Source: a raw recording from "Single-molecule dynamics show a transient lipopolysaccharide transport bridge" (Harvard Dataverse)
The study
The authors label one subunit of the machine at a time (LptA, B, C, D or E) and film single molecules in bacteria, inferred to be live Escherichia coli. These proteins carry LPS from the inner to the outer membrane.

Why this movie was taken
It is one of many recordings made to track molecules or measure spot lifetimes under different conditions and controls; its 0.10 s frame interval is the tracking type. Grey spots are fluorescently labelled LptC, the inner-membrane-anchored subunit (tag and dye unknown). Cells carry arabinose-inducible LptC(G153R), a mutant with disrupted LptA binding, induced before filming (dose unknown). The record does not say whether the mutant copy itself is labelled. TIRF lights only the cell side next to the coverslip; outlines are not shown. One panel: 150 frames, 0 to 15.2 s, the start of a 41 s recording; a spot-rich 30.7 µm crop, 0.080 µm per pixel. Smoothed, background-subtracted, fixed contrast, no bleach or drift correction. Spots can vanish by bleaching, blinking or leaving the lit zone; some may be dye on the glass. No stimulus during filming.

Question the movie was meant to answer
How do labelled LptC molecules behave over time when LptC(G153R) is induced, compared with uninduced cells?

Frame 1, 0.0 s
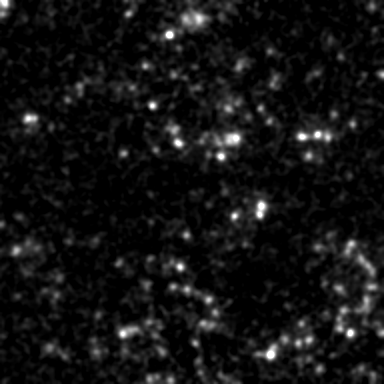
In Gram-negative bacteria such as E. coli, the Lpt machine carries LPS from the inner membrane to the cell surface. From other work, LptB2FG uses ATP to extract LPS from the inner membrane and passes it to LptC, whose single transmembrane helix anchors a periplasmic β-jellyroll domain. LptC hands LPS to LptA, which bridges the periplasm to LptDE in the outer membrane. An LptC molecule in a complete bridge should barely move, because it is tied to both membranes, whereas one without a bridge should diffuse in the inner membrane. LptC(G153R) binds LptA poorly, so its induction probes how far LptA holds LptC in place. If the labelled copy is wild type, the mutant could also compete for its place on LptB2FG.

At the start, labelled LptC occupies many separate sites, some isolated and others grouped in short rows and clusters that probably lie within individual cells. Compact, bright spots fit molecules that stayed nearly still during the exposure, and the brightest may hold several LptC copies. Fainter, blurred patches could be moving molecules, overlapping neighbours or LptC deeper in the excitation field. One frame cannot separate bridged from mobile LptC; persistence and displacement in later frames will be the test.

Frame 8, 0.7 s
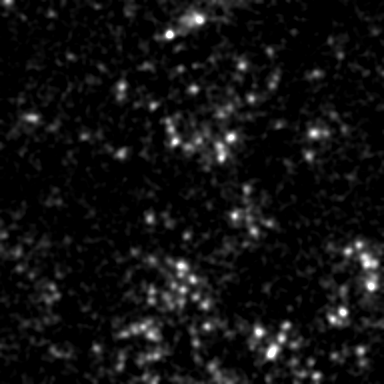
LptC now separates into two behaviours: most labelled molecules shift within a few tenths of a second, while a minority hold their place. In the group of spots just right of the field's centre, a bright pair breaks up after about 0.2 s into several dimmer spots spread over just over 3 µm, roughly a cell's length, yet the spot beside it stays put throughout. The dense group below and to the left, probably one or more cells, redraws its pattern at almost every frame, too crowded to link individual paths.

Such quick rearrangement fits LptC diffusing in the inner membrane on its single helix without a complete bridge to hold it, though blinking and movement in and out of the lit zone probably contribute. The stationary spots could be LptC still held in bridges, or dye on the glass. The dispersed pair also shows that a compact, bright spot at 0 s did not guarantee lasting immobility. Without uninduced cells, the mobility cannot be assigned to G153R.

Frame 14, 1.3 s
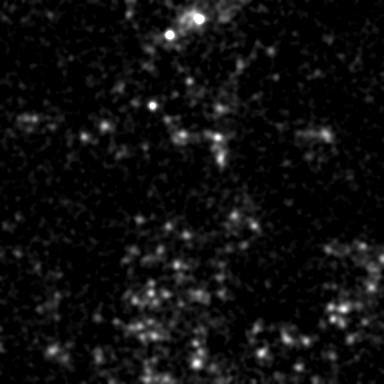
LptC is still mostly mobile, and the cell envelope now appears to limit how far it spreads. On the right, a close pair of spots becomes one compact, bright spot at about 0.9–1.0 s, then spreads by 1.3 s into a streak nearly 3 µm long and narrow. That fits a few LptC molecules crossing paths and separating along the inner membrane of a single cell, rather than a stable cluster.

A minority keep their sites throughout: the two brightest spots near the top, the stationary one noted earlier beside the dispersed pair, and a small one above the centre that ends brighter. One spot just below centre nearly vanishes at 1.0 s and returns in place, as expected for a blinking, held molecule. Bridged LptC or dye on the glass could explain these.

Inside the crowded group, one spot can be tentatively followed after all, wandering only about 0.4 µm, so mobility may be graded: perhaps some LptC still bound to LptB2FG.

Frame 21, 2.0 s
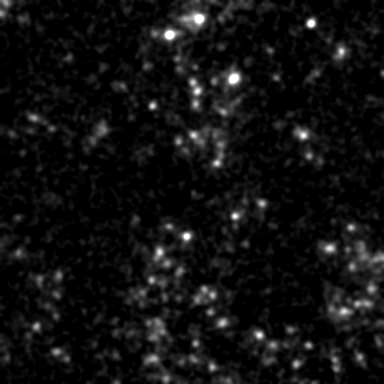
LptC now shows intermediate behaviour between free diffusion and fixed anchoring: some molecules slow or pause, then move on. On the right, the streak condenses into two bright spots about 0.9 µm apart that shift no more than about 0.3 µm from 1.4 to 1.6 s. One is then lost, and the other shifts and dims. Just below and right of centre, a spot creeps about 0.7 µm over 0.5 s while its neighbour stays fixed. Brief binding to LptB2FG or a short-lived bridge could cause such pauses, but random diffusion within a small envelope also gives short ones.

New held spots also appear. One above centre persists from about 1.6 s and brightens sharply in place at 1.9 s, perhaps as a second LptC arrives or a dye recovers from blinking. The isolated one at upper right switches on at full brightness at 1.6 s, at the same site where a spot had flashed for a single frame at 1.2 s, and stays put. An on-off-on sequence in one place, with no mobile LptC around it, points to a blinking dye, probably on the glass, rather than to LptC arriving and being caught. The two brightest top spots remain fixed.

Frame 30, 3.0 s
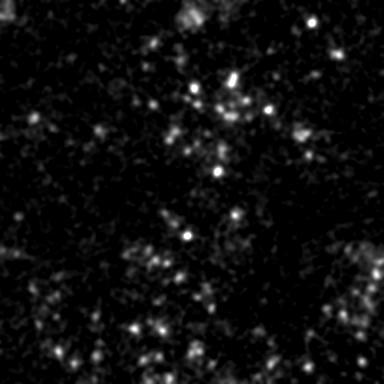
Long-held LptC now leaves the stationary fraction. Of the two brightest top spots, fixed since the start, one is gone by 2.2 s and the other fades between 2.3 and 2.4 s. The second leaves a diffuse patch about 2 µm across that was already faintly present. The patch barely flickers from frame to frame, unlike the cells in which LptC moves, so it could be a damaged cell or fluorescent debris, and it does not show that the lost spot sat on a healthy envelope. Neither spot visibly moves off before it vanishes, so bleaching explains the losses as well as release from a bridge does.

LptC also gathers briefly. Right of the upper-middle group, a modest spot brightens sharply by 2.2 s, shows two lobes at 2.4 s and dims by 3.0 s, all within about half a micron. This fits a second molecule lingering beside the first, or a dye recovering and then bleaching.

Below the held bright spot above centre, several molecules redistribute over 2–3 µm, as expected for unbridged LptC. The isolated upper-right spot and one just below centre remain fixed.

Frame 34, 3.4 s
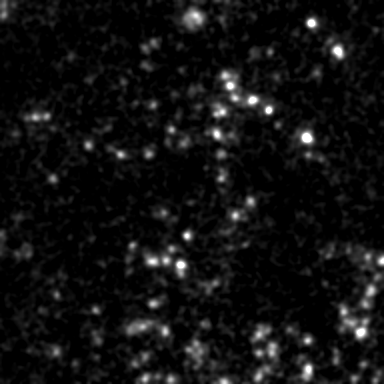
LptC keeps exchanging between confined and spreading states, with neighbouring molecules behaving differently. At lower left, one of two bright spots smears along a band about 2.5 µm long, while the spot at its right end barely shifts. This fits LptC diffusing along one envelope beside a molecule that is held or paused.

Apparent gathering also recurs: on the right, a patch brightens at 3.1 s, becomes diffuse at 3.2 s and is compact and very bright by 3.4 s. The quick reversal argues for a few molecules crossing within a small area, or dye recovery, rather than a growing LptC complex.

A bright spot just above the centre elongates, dims and ends about 0.5 µm away as faint lobes. Unlike the abrupt losses near the top, this could include release, although bleaching that unmasks a neighbour would look similar. Three spots in the upper-middle group hold position from 3.1 to 3.4 s, and the isolated upper-right spot stays fixed, so a slow minority persists.

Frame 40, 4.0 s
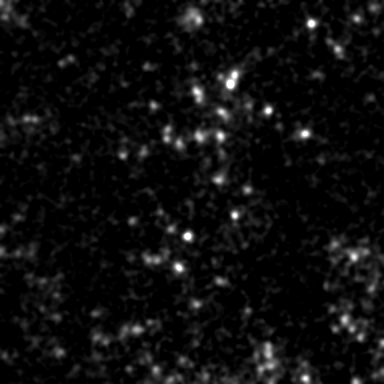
LptC's slow minority now contains molecules that look alike but last differently, which is where anchoring and dye loss must be told apart. In the upper-middle group, one of the three held spots vanishes at 3.6 s, returns in place at 3.7 s and is gone by 4.0 s, while its right-hand neighbour never moves. Blinking then bleaching of a held molecule explains this best, though release cannot be excluded.

Farther right, the very bright spot drops abruptly at 3.7 s but leaves a dimmer one nearby, so it probably contained at least two labelled LptC copies.

Meanwhile, mobile LptC still explores the envelope. At the group's top, two spots merge by 3.8 s and show two lobes again by 4.0 s, a brief encounter rather than assembly. Near the centre, one spot creeps upward, fades, and a spot reappears about 0.9 µm from its start, possibly the same molecule, beside a neighbour that stays fixed.

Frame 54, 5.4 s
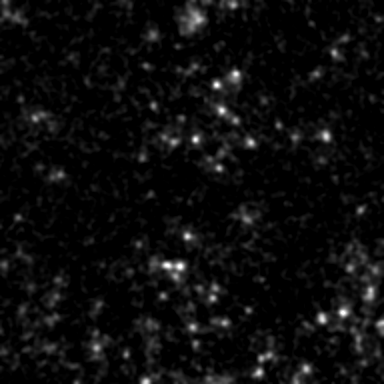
LptC signal thins across the whole field in this interval, and three held sites are lost while the molecules around them keep redistributing. The number of bright spots drops from about 74 around 3.5 s to about 46 between 4.1 and 4.9 s, in all parts of the field together. Fixed spots also dim by roughly 10–30%, so a small change in lighting or focus probably adds to bleaching and blinking here.

The spot isolated at the right edge of the upper-middle group and another just right of centre stay fixed through 4.5 s and are missing at 4.7 s. The isolated upper-right spot, in place since 1.6 s, is gone by 5.2 s. No outward path is seen, so bleaching is the simplest reading, and these lifetimes cannot be taken as bridge lifetimes. In the upper-middle group, compact spots give way to dim haze at 4.7 s, then reappear by 5.2 s, some at new sites, while the spot just below centre stays sharp.

Below that survivor, one LptC spot stays near its site while a neighbour, about 2 µm away at 5.2 s, appears only 1 µm away by 5.4 s. If this is the same molecule, it is diffusing along an envelope past a held or paused one.

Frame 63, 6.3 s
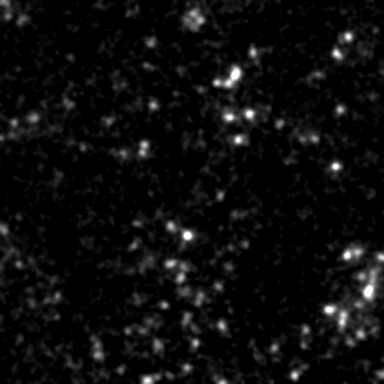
LptC shows both persistence and rapid turnover of sites within the same neighbourhood, so mobility and dye behaviour must be read together. At the top of the upper-middle group, one site holds from 5.4 to 6.3 s and becomes much brighter by 5.7 s. A second spot then resolves 0.7–1 µm from it, which fits another LptC lingering beside a held one. Just below, the spots fade to haze at 6.0 s, yet three sharp ones are present by 6.3 s; molecules pausing or dyes recovering could both do this.

To the right, a bright spot disappears by 5.7 s as another appears 2.6 µm away and then holds until 6.3 s. These are probably two molecules, because a single-helix inner-membrane protein diffuses at about 0.2–0.4 µm²/s (PMC4276291) and would cover only 0.3–0.4 µm in one frame. The new spot switches on in one step where no LptC had been moving, so it could well be dye on bare glass rather than LptC caught in a bridge.

The spot just below centre dims and recovers without moving, consistent with blinking of a held molecule or dye on the glass.

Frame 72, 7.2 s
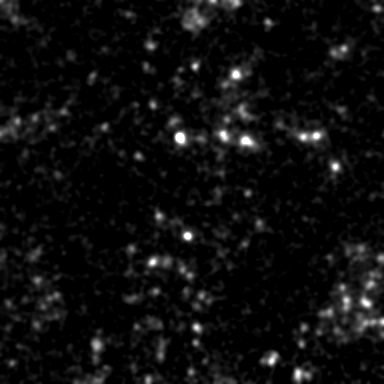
LptC's slow minority includes molecules held in place and one that wanders slowly. In the upper-middle group, the lowest of the three spots shifts only about 0.5 µm over 0.9 s. A freely diffusing single-helix protein in this membrane would typically cover about 0.9–1.2 µm in that time (0.2–0.4 µm²/s, PMC4276291), so docking on LptB2FG without a bridge is possible, but one short path cannot exclude slow free diffusion. Its two upper partners part company: the left one falls below half brightness by 6.9 s, while the right one keeps its site to 7.1 s before only a weaker signal remains about 0.8 µm away at 7.2 s. Bleaching or release could explain both. The site above them and the one to the right, held since 5.7 s, stay fixed.

The spot just below centre drops to less than half its brightness at 6.4–6.6 s and recovers in place by 7.1 s. A sustained partial dip suggests at least two dyes there, one of them blinking. To its upper left, another spot stays within about 0.4 µm from 6.5 s onward.

Left of the upper-middle group, faint LptC spots scatter at 6.6–6.7 s, and a very bright one forms by 7.2 s where two faint lobes sat at 7.1 s. Crossing molecules or dye recovery could explain it.

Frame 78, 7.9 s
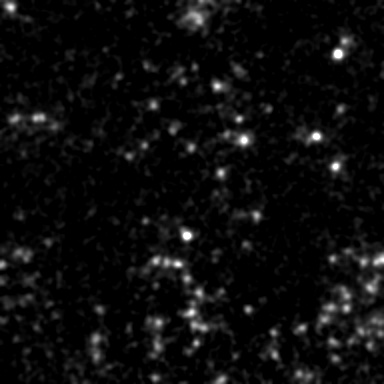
LptC signal passes between nearby sites here, and more than one molecule is involved. In the upper-middle group, a spot just below the long-held top site stays put from 7.3 to 7.5 s, and by 7.7 s the bright spot lies nearly 1 µm away, where it stays to 7.9 s. A faint spot was already beside the second site at 7.4–7.5 s, and at 7.7 s both sites are lit, the first now dim. Two molecules, one fading as the other brightens, explain this more safely than one LptC released from a tether and caught again. The top site fades into a faint smear, through bleaching or release.

The very bright LptC spot that formed by 7.2 s is also short-lived: it elongates at 7.3 s, then a dimmer spot drifts until it is about 1.2 µm from the start by 7.9 s. Crossing molecules now look more likely than simple dye recovery. On the right, a pair merges and dims by 7.4 s, then leaves one bright spot near the original right-hand site.

A slow minority persists. The brightest spot in the row barely shifts, its left neighbour disappears and returns almost in place, and the spots below it and to its lower right stay fixed. At upper right, a bright spot appears abruptly at 7.5 s over faint LptC and holds, possibly recovered dye.

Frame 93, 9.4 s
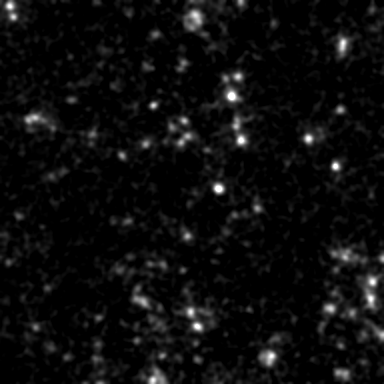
LptC keeps switching between held and mobile states, and one molecule I took for possible recovered dye now behaves as membrane protein. At upper right, the bright spot is lost by 8.4 s, one returns at its site at 8.9 s, and by 9.4 s it lies about 0.8–1 µm away, elongated. A second spot shares this narrow stretch from 7.9 to 8.5 s, so LptC is moving within one envelope and the returning spot may be a different molecule.

The spot just below centre, held since the start, now breaks its pattern. It stays bright to 8.9 s, then falls to about a third of its brightness by 9.3 s, and at 9.1–9.2 s a second lobe lies about 0.6 µm from it. That fits several dyes at the site, with one LptC moving off, or another passing close as dyes bleach; a weaker signal remains near the old site.

On the right, occupancy passes between two sites 0.9 µm apart: both are lit at 8.9 s, then only the left one. Two molecules, one bleaching or blinking, explain this more safely than a hop. The spot below the row creeps, shows two lobes at 8.9 s and ends bright, 1.2 µm from its start, so this too may involve two molecules. The spot at far right stays fixed, with no mobile LptC near it.

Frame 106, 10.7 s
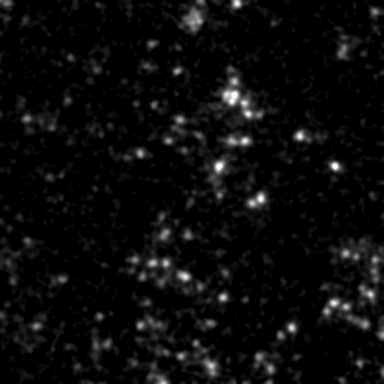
LptC just right of centre, below the row, loosens from a compact bright spot into motion along one axis. It dims at 9.6 s and spreads into a line of lobes by 9.8 s. The brightest lobe then shifts position, ending at 10.7 s about 1.7 µm from its 9.4 s site, with a faint lobe left near the start. This fits several LptC molecules diffusing along one envelope after crossing or pausing together, more than one molecule released from a bridge.

Higher in the upper-middle group, two sites stay occupied while LptC around them rearranges, so held or docked molecules probably share envelopes with mobile ones. Lower right of centre, a spot becomes very bright at 10.0 s, dims by 10.3 s and is a close pair by 10.7 s, another brief encounter or blink. On the right, LptC fades and reappears about 0.7 µm away, possibly as a different molecule.

The far-right spot never moves and no mobile LptC comes near it, so dye on glass is its likelier explanation. The dim one just below centre is mostly found at its site and has moving neighbours, so it could still be LptC held on an envelope.

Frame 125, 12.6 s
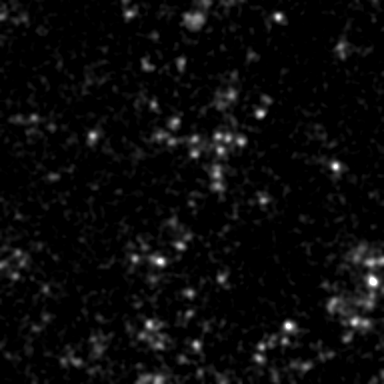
LptC keeps reusing the same narrow track below the row, which strengthens the earlier reading that these molecules move along a single envelope. There, LptC dims at 11.0 s, is very bright and elongated at 11.3 s, and by 11.6 s lies as four lobes along about 2.6 µm. Lobes are still scattered along that line at 12.6 s. Several LptC copies spreading after an encounter fit better than one fast molecule. The row just above behaves similarly along its own axis, condensing into a bright line at 12.3 s and opening into separate spots by 12.6 s.

Long-held signal is also lost. The spot just below centre, traceable near its site since 0 s, drops close to background at 11.3 s after its earlier stepwise dimming, as expected when the last of several dyes bleaches, though release is not excluded. Higher up, the two bright neighbouring sites last until 11.3 s but fade by 11.6 s, through bleaching or release.

A slow minority remains. One member of the pair lower right of centre stays within about 0.9 µm after its partner is lost, perhaps docked on LptB2FG, and the far-right spot remains fixed. Near the top, a new spot switches on at 11.7 s and holds where no LptC had been moving, so dye on the glass is likelier than arrest.

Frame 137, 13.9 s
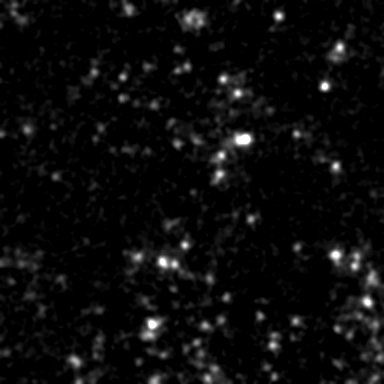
LptC gathers for longer than usual at the right end of the row. The four spots there at 12.6 s dim and scatter by 13.1 s, then a bright spot appears at 13.3 s and stays within about half a micron, ending as two touching lobes at 13.9 s. Several copies pausing near each other, perhaps on LptB2FG, explain this better than one crossing, though dye recovery could add signal. At 13.7 s this site and the track below form one oblique line, but the positions LptC has used so far outline two rods set nearly at right angles, so these are probably two neighbouring cells.

New fixed spots appear: a bright one at upper right and a dim one beside the lower-right group switch on together at 12.9 s and barely move for a second. Both lie where no LptC has been moving, so recovered dye or dye landing on the glass is likelier than arrest on a bridge. A bright spot left of the lower-right group dims by 12.9 s as another lights about 1 µm away, in a stretch where LptC keeps moving.

Within the lower-right group, LptC rearranges at nearly every step, yet one site at its right edge dims and relights in nearly the same place, through blinking or reoccupation.

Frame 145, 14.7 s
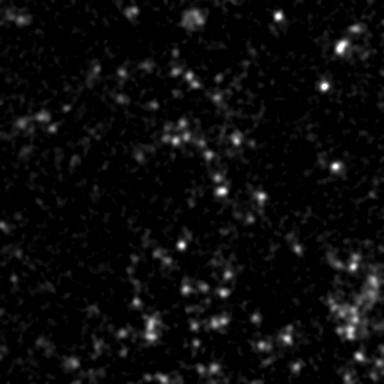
LptC at the right end of the row loses its gathering: the two touching lobes resolve into a bright spot and a weaker neighbour by 14.3 s, and after 14.4 s only a modest spot is left. A pause of several copies, followed by dispersal or bleaching, fits better than a lasting assembly. On the track below, a lobe travels about 1.2 µm along the axis by 14.4 s, then holds to 14.7 s, probably diffusion followed by a pause. At 14.7 s, spots left of the row and on the track line up as one arc over 6 µm long. The arc crosses rods that LptC has outlined separately until now, so it is probably a chance alignment of molecules in neighbouring cells rather than one long envelope.

Left of centre and lower down, a bright LptC pair gives way by 14.2 s to a faint curved trail. The spot above it disappears, then a bright one lies within 0.3 µm at 14.7 s, through blinking or reoccupation.

At upper right, LptC signal passes between sites about 2 µm apart and both end occupied, so more than one molecule is involved. Nearby, two bright spots and the far-right one stay fixed.

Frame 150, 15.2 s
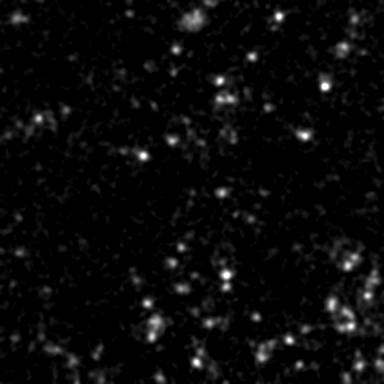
LptC signal loses two of its longest-held sites, while mobile copies keep reusing the same stretches of envelope. The far-right spot, fixed since 5.7 s, vanishes between 14.7 and 14.8 s with no outward path. The small spot above the centre, at its site since 0 s, fades to near background at 15.0–15.1 s; only a weak trace remains at 15.2 s, so this may be a blink. Both stand apart from any mobile LptC, so bleaching or blinking of dye on the glass explains them best, although bridged LptC is not excluded.

The spot that appears next on the right, at 14.9 s, lies nearly 4 µm from the lost far-right one, too far to be the same molecule. It brightens, shows two lobes 0.7 µm apart at 15.1 s and closes up by 15.2 s, probably at least two LptC copies lingering together.

The 6 µm arc breaks up, leaving one dimmer held spot at its former bright end. Just above, a spot holds until 15.1 s, then gives way to faint lobes, through release or bleaching. At upper right, LptC spreads along a line about 2.5 µm long, then dims, as expected for diffusion along one envelope. The two bright spots nearby stay fixed, so moving and stationary signals both persist to the end.

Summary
LptC, held by one transmembrane helix, takes LPS from LptB2FG and passes it to LptA, whose bridge to LptDE should immobilise it. Labelled LptC behaved heterogeneously throughout. From 0.7 s, many spots rearranged within tenths of a second; over the movie only about 30% of spots were found in the same place 0.3 s later. Summed over time, the moving signal outlines rods about 3 µm long, and the lines seen around 1.3, 9.8 and 11.6 s run along such rods, as expected for several copies diffusing in one envelope. A minority held still: the small spot above centre from 0 to about 15 s, one just below centre to 11.2 s (dimming sharply near 9.2 s), two top spots to 2.2–2.4 s, the upper-right spot from 1.6 to 5.1 s and the far-right spot from 5.7 to 14.7 s. Several of these, including the small, upper-right and far-right ones, stand alone with no mobile LptC around them, so they are probably dye on the glass. Inside the rods, molecules paused or crept (1.4–1.6 s, 6.3–7.2 s), possibly docked on LptB2FG, or simply diffusing slowly. Local gatherings usually lasted under a second (7.2–7.9 s, 13.3–14.3 s). Most fixed spots vanished without a visible path, so bleaching or blinking explains their loss as well as release does. The number of bright spots fell by about a quarter in the first few seconds, dipped near 4–5 and 12 s, and was otherwise fairly steady, with no clear shift in mobility.

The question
This movie answers partly. With LptC(G153R) induced, labelled LptC is mostly mobile, best seen at 0.7–1.3 s and 9.4–11.6 s, with pauses at 1.4–1.6 s and 6.3–7.2 s. That fits incomplete anchoring, but this recording shows no uninduced cells. In two uninduced recordings from the same collection, the same measure (spots found in place 0.3 s later) gave 39% and 24%, against 31% here and 31% in another induced recording. That simple test shows no consistent difference, though it is crude, and dye, date and crowding may differ. We also do not know whether the labelled copy is mutant or wild type. The longest-held spots here are poor evidence for bridges, because many lie apart from cells, so neither the bridged fraction nor bridge lifetime can be taken from this recording.

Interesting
1. LptC signal recurs at the right-hand site despite fading between visits. That site lies in one rod about 2.8 µm long, so return of confined molecules explains most of it. One half-micron neighbourhood was lit in 62 of 150 frames, against 41 for another about 1.1 µm away in the same rod, so a favoured docking place, such as clustered LptB2FG, is only a weak possibility. Confidence is low. Test: two-colour imaging with labelled LptB, and recurrence compared with randomised positions.

2. A hazy patch about 2 µm across near the top keeps its place throughout. It fades early, then stays nearly constant from about 4 s, and flickers far less than the rods. It could be a damaged cell full of label or fluorescent debris, so its texture should not be read as LptC motion. The persistence is clear; the cause is a guess. Test: brightfield, a membrane dye and a viability stain.

3. After the early fall, spot numbers stay near 55–60 per frame on average although individual spots disappear. LptC arriving from unlit membrane, or dyes recovering, could replenish them. Confidence is moderate that some replacement occurs, low on its source. Test: count spots over 41 s at several laser powers, compare with fixed cells, and bleach locally.

